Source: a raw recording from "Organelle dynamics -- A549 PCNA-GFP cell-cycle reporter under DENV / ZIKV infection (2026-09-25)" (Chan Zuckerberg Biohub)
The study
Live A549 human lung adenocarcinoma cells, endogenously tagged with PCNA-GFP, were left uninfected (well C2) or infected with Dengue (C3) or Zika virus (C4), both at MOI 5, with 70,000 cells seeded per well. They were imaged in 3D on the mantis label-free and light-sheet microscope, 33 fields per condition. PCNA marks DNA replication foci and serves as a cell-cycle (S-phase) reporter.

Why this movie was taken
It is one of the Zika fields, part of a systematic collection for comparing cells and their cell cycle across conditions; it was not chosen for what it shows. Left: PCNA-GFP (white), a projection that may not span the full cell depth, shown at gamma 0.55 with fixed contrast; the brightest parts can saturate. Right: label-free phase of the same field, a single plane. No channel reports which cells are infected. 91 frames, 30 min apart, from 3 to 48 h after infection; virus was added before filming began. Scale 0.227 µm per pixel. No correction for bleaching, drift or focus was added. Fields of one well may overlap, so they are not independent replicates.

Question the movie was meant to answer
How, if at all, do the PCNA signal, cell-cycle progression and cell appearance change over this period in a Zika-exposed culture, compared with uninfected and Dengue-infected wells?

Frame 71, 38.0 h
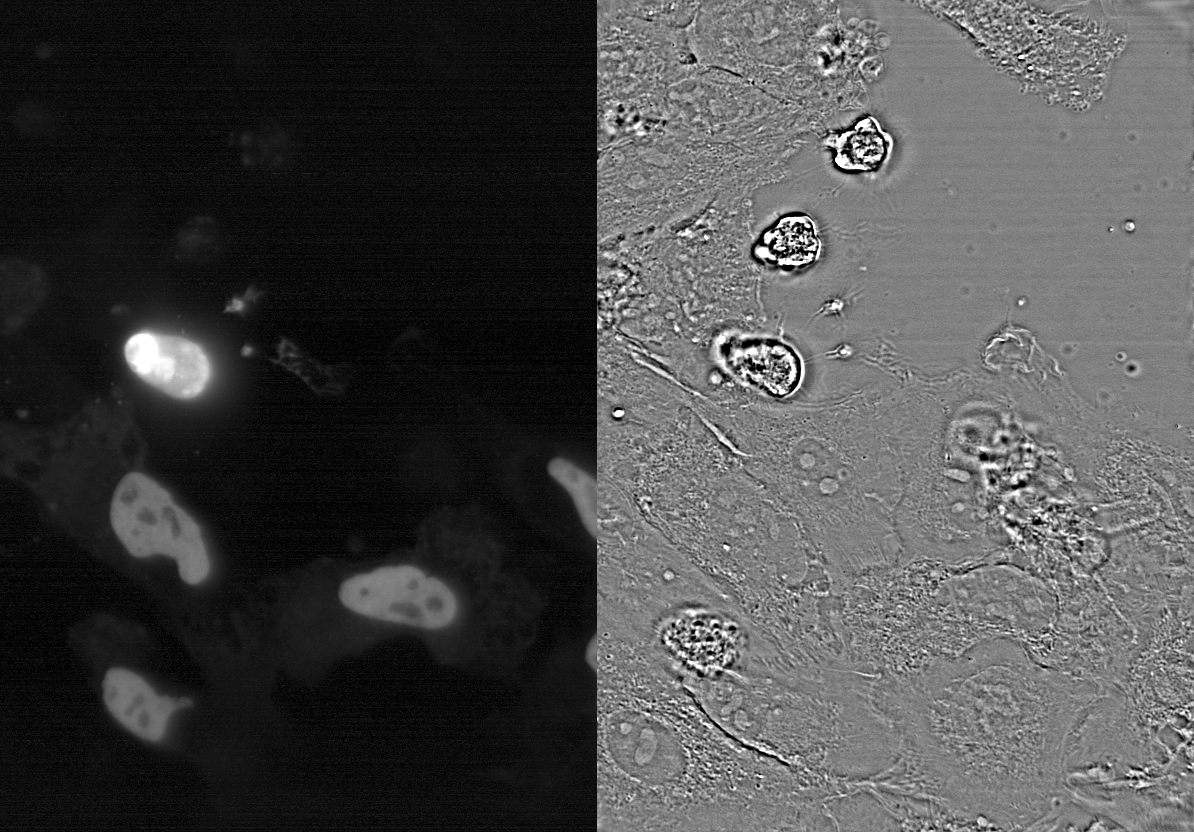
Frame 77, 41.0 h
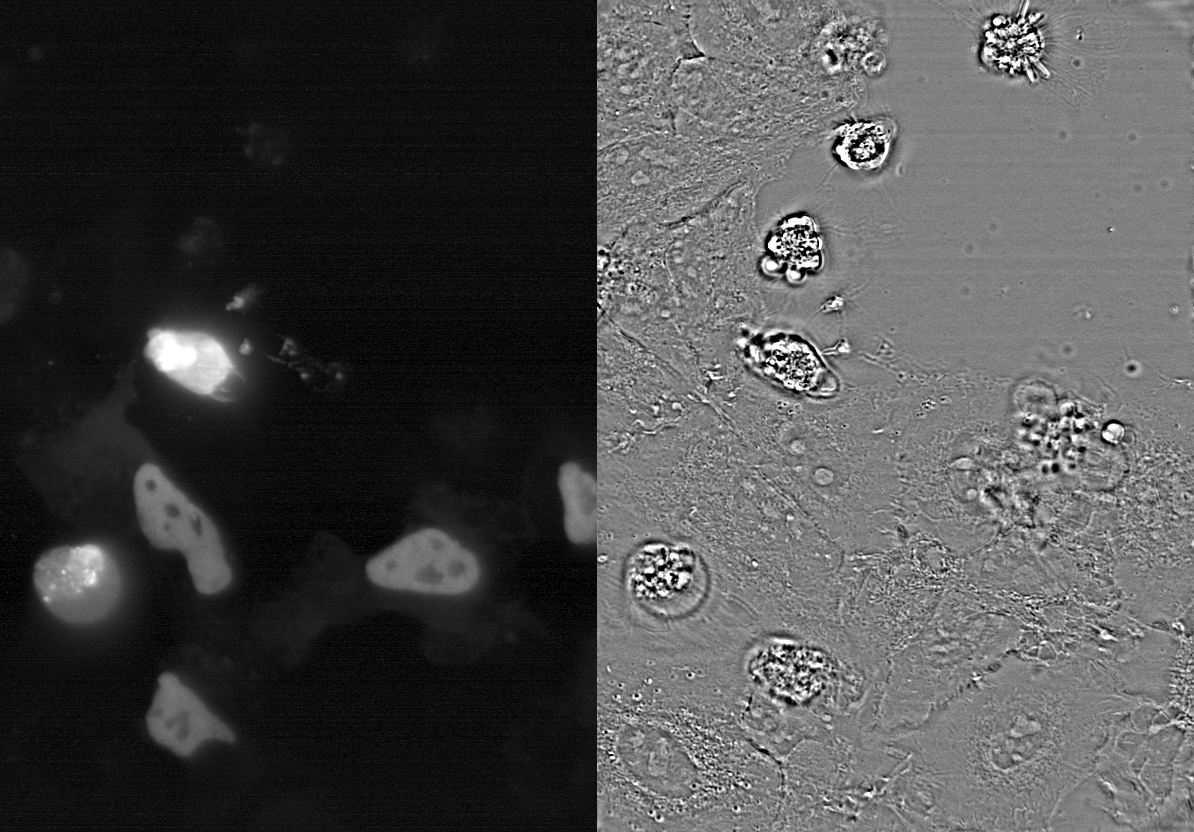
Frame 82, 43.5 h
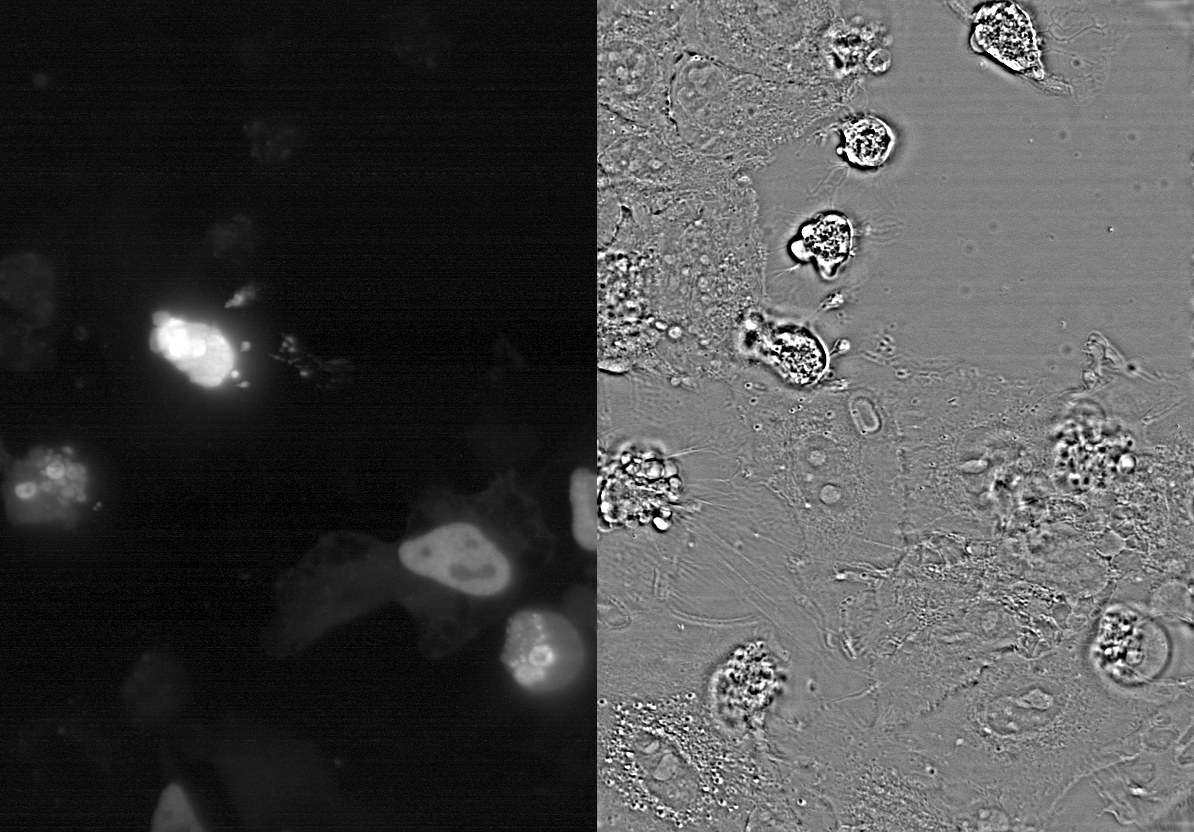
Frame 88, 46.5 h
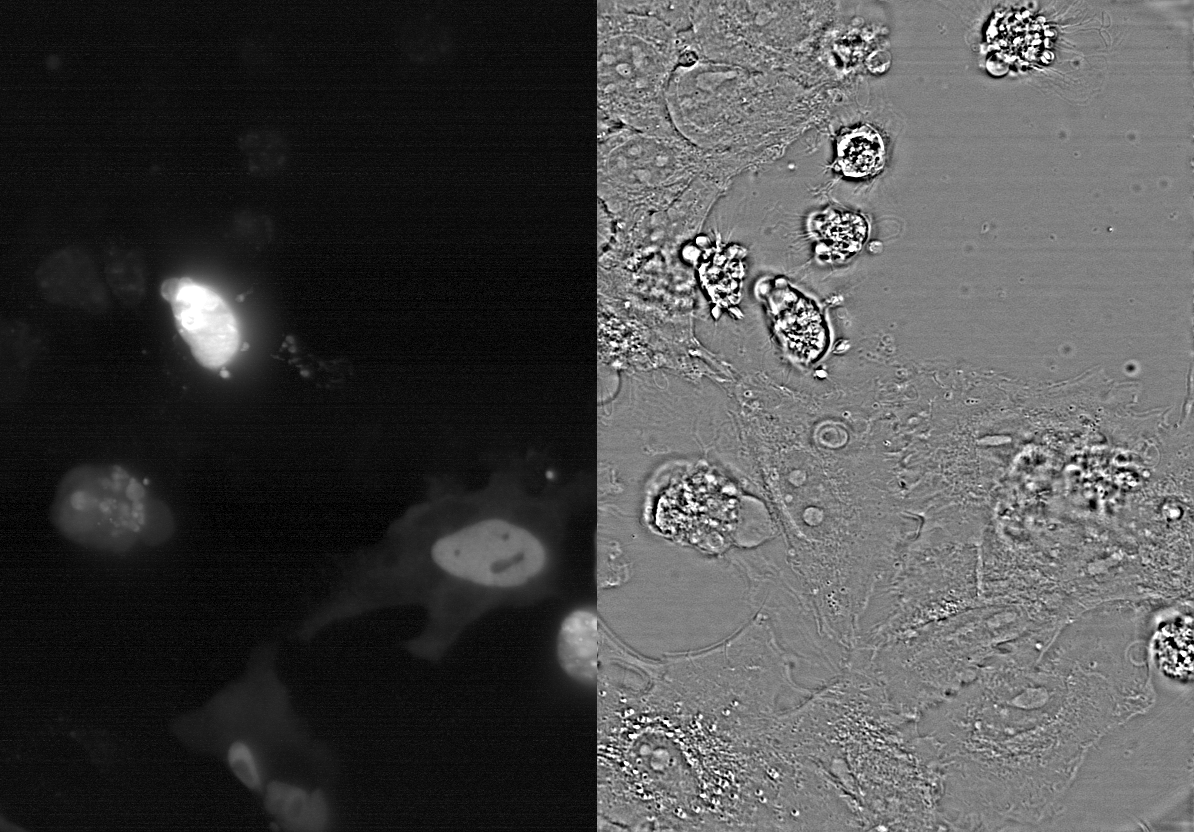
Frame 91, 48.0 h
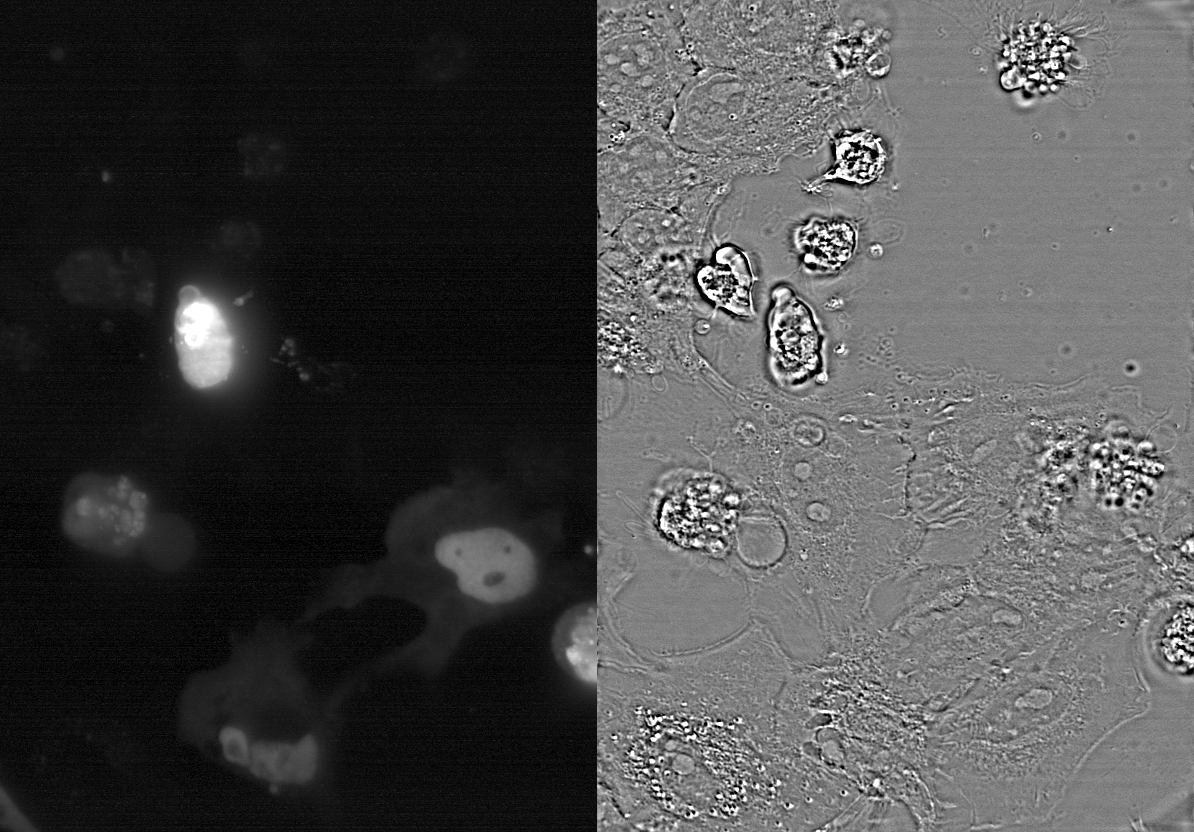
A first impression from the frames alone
The dying cell leaves a PCNA-containing footprint that beads and persists for about 13 h. Seen: when the uppermost labelled cell contracts, it leaves a branched network of PCNA-GFP-bearing fibres where it was attached. By 36-38 h the network is cut off from the corpse. It breaks into beads and patches, and part of it is still there at 48 h. Established: retraction fibres can bead, and other work describes membrane footprints left by dying adherent cells that round up into vesicles and may carry viral material. Inference: this could be such a footprint, made visible only because this cell has much cytoplasmic PCNA. In an infected culture, an anchored deposit of cytoplasm could present antigen or virus to neighbours. The background and notes mention remnants but not this possibility, and this cell is not known to be infected.

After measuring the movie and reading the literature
Dying cell leaves a long-lived beaded footprint
One brightly labelled cell in a Zika-exposed dish shrank and died, and within an hour a network of its material appeared on the patch it had occupied, broke from the corpse, partly rounded into micrometre-sized beads and was still there 13 hours later; this resembles the already published "footprint of death".

Limits first. This rests on one labelled cell; about 8 labelled deaths in three other infected movies, counted by eye, left no such lattice, and the two uninfected movies opened showed no labelled death. Nothing here marks apoptosis, sealed membrane, infection or viral cargo.

For that cell the observation is real. Between 34.0 and 34.5 h it collapses from 2231 to about 600 um2 and blebs. A branched GFP network then lies on the ground it had occupied, separates from the corpse, partly beads and lasts to 48 h. The far lattice lies 87-97% inside the earlier cell outline, splits from 2-3 to 7-9 pieces, and keeps 70-81% of its 36.5 h signal at the end. Beading is partial: signal concentration barely changes.

The first reader's timing needs correcting. At 34.5 h the later lattice area holds no measurable GFP (z -0.9), rising to z 13 an hour later, while phase passes from thin fibres to thick branches. Separation is complete in GFP by 36.5-38 h, yet a phase tether to the nearest node survives to about 40.5 h. Saturation, focus and background do not explain the network. The projection may not span the full depth, so it could exaggerate the delay or the late, abrupt dimming.

The best explanation is a footprint of a dying cell, as published for several cell types including influenza-infected A549 (PMC12528690): anchored fibres that round into vesicles and retain GFP. In phase, 3 of 3 unlabelled free-edge deaths examined left thin fibres. Later thickening was clear in 1, absent in 1 and unmeasurable in 1, so the two-step order is not general even here.

Living-cell residue is less likely, not excluded. Across 51 overlapping comparisons the live cell's bared ground gave about 13% residual signal in total; the large hits coincide with neighbouring labelled cells. Dim strands near living cells lasted about 3 h, none 13 h.

What is left beyond print is the long record and the delayed arrival of cytosolic label, where the paper places deposition at retraction, before blebbing. Processes that form after blebbing are known (PMC4490561) and could supply it. With 30 min sampling and one labelled cell, that is a lead. The suggestion of viral or antigen deposit is published for influenza and untested here.

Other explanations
1. Retraction fibres or migrasomes of a living cell (8%): against, the same cell alive left no confirmed comparable residue in 51 overlapping 3-h comparisons. Results against me: summed residue there was 53.7 of 411 um2 uncovered, about 13%, not zero; the listed sizeable hits (20.4, 3.9 and 22.0 um2) fall where other labelled cells abut the mask, an attribution by eye. Dim isolated strands near living cells lasted at least 2.5-3.5 h. No lasting 13 h example was seen. 
2. Fibres still part of the corpse (5%): true of the near node until about f76; the far lattice stays put as the corpse turns. 
3. Apoptopodia or re-extended blebs laid over the fibres (main or partial route for about 25%): fits appearance after blebbing; the pattern within the old outline and pre-existing fibres favour re-use of old attachments. Overlaps with the footprint reading. 
4. Imaging artefact (under 2%): no saturation at f64, no repeated frames, stable sharpness of a neighbour nucleus (0.0372 and 0.0366), flat background, and phase agrees. The projection may miss part of the depth, so faint basal GFP at f64 could be under-represented; the live cell's thin margin was visible one frame before and phase changes too, so it is unlikely to create the network, but it could affect the apparent delay and the late drop. Gamma was undone before measuring; no averaging over frames. 
5. Zika-specific effect: cannot be judged.

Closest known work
Nearest, opened: PMC12528690 (Nat Commun 2025), 'footprint of death'. Same: adherent dying cells, including influenza-infected A549, contract and leave an anchored fibrous footprint that rounds into about 2 um vesicles and retains free GFP; for influenza, viral protein, occasional virions and onward infection are shown. Differs: rounding was quantified over hours, not 13 h; deposition is described at retraction, before blebbing, whereas here GFP appears 0.5-1 h after contraction in an already blebbing cell. A word search found neither Zika nor dengue in it (the same search missed '24 h', which is in the text, so it is imperfect). 
What is left as new: a long record in one cell in a Zika-exposed culture, and the delayed GFP arrival. 
PMC4490561 (passages opened): beaded apoptopodia in monocytes; apoptopodia form after the onset of blebbing; beaded ones not found in the epithelial and neuronal cells tested. 
Not opened, openings only: PMC5674152, PMC7617726 (migrasomes), PMC9965858 (vesicles in Zika and dengue), PMC7349056 (Zika-induced death in A549).

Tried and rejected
A speckled arc in uninfected C_2_0354 looked like a long-lived deposit; at high gain it is moving perinuclear granules in a living unlabelled cell. 
Automated search for static off-cell deposits: found both remnants in the main movie (33.8, 25.1 um2); largest elsewhere 9.1 and 7.9 um2 in C_2_0104, seen as arcs along living cell edges, and 4.3 um2 in C_4_0071, unexplained dim debris. It is insensitive near bright corpses. 
The near-node intensity ('bead1') is invalid after about f81 as the corpse enters it. Phase texture for the upper f67 cell is invalid as the corpse moved in.

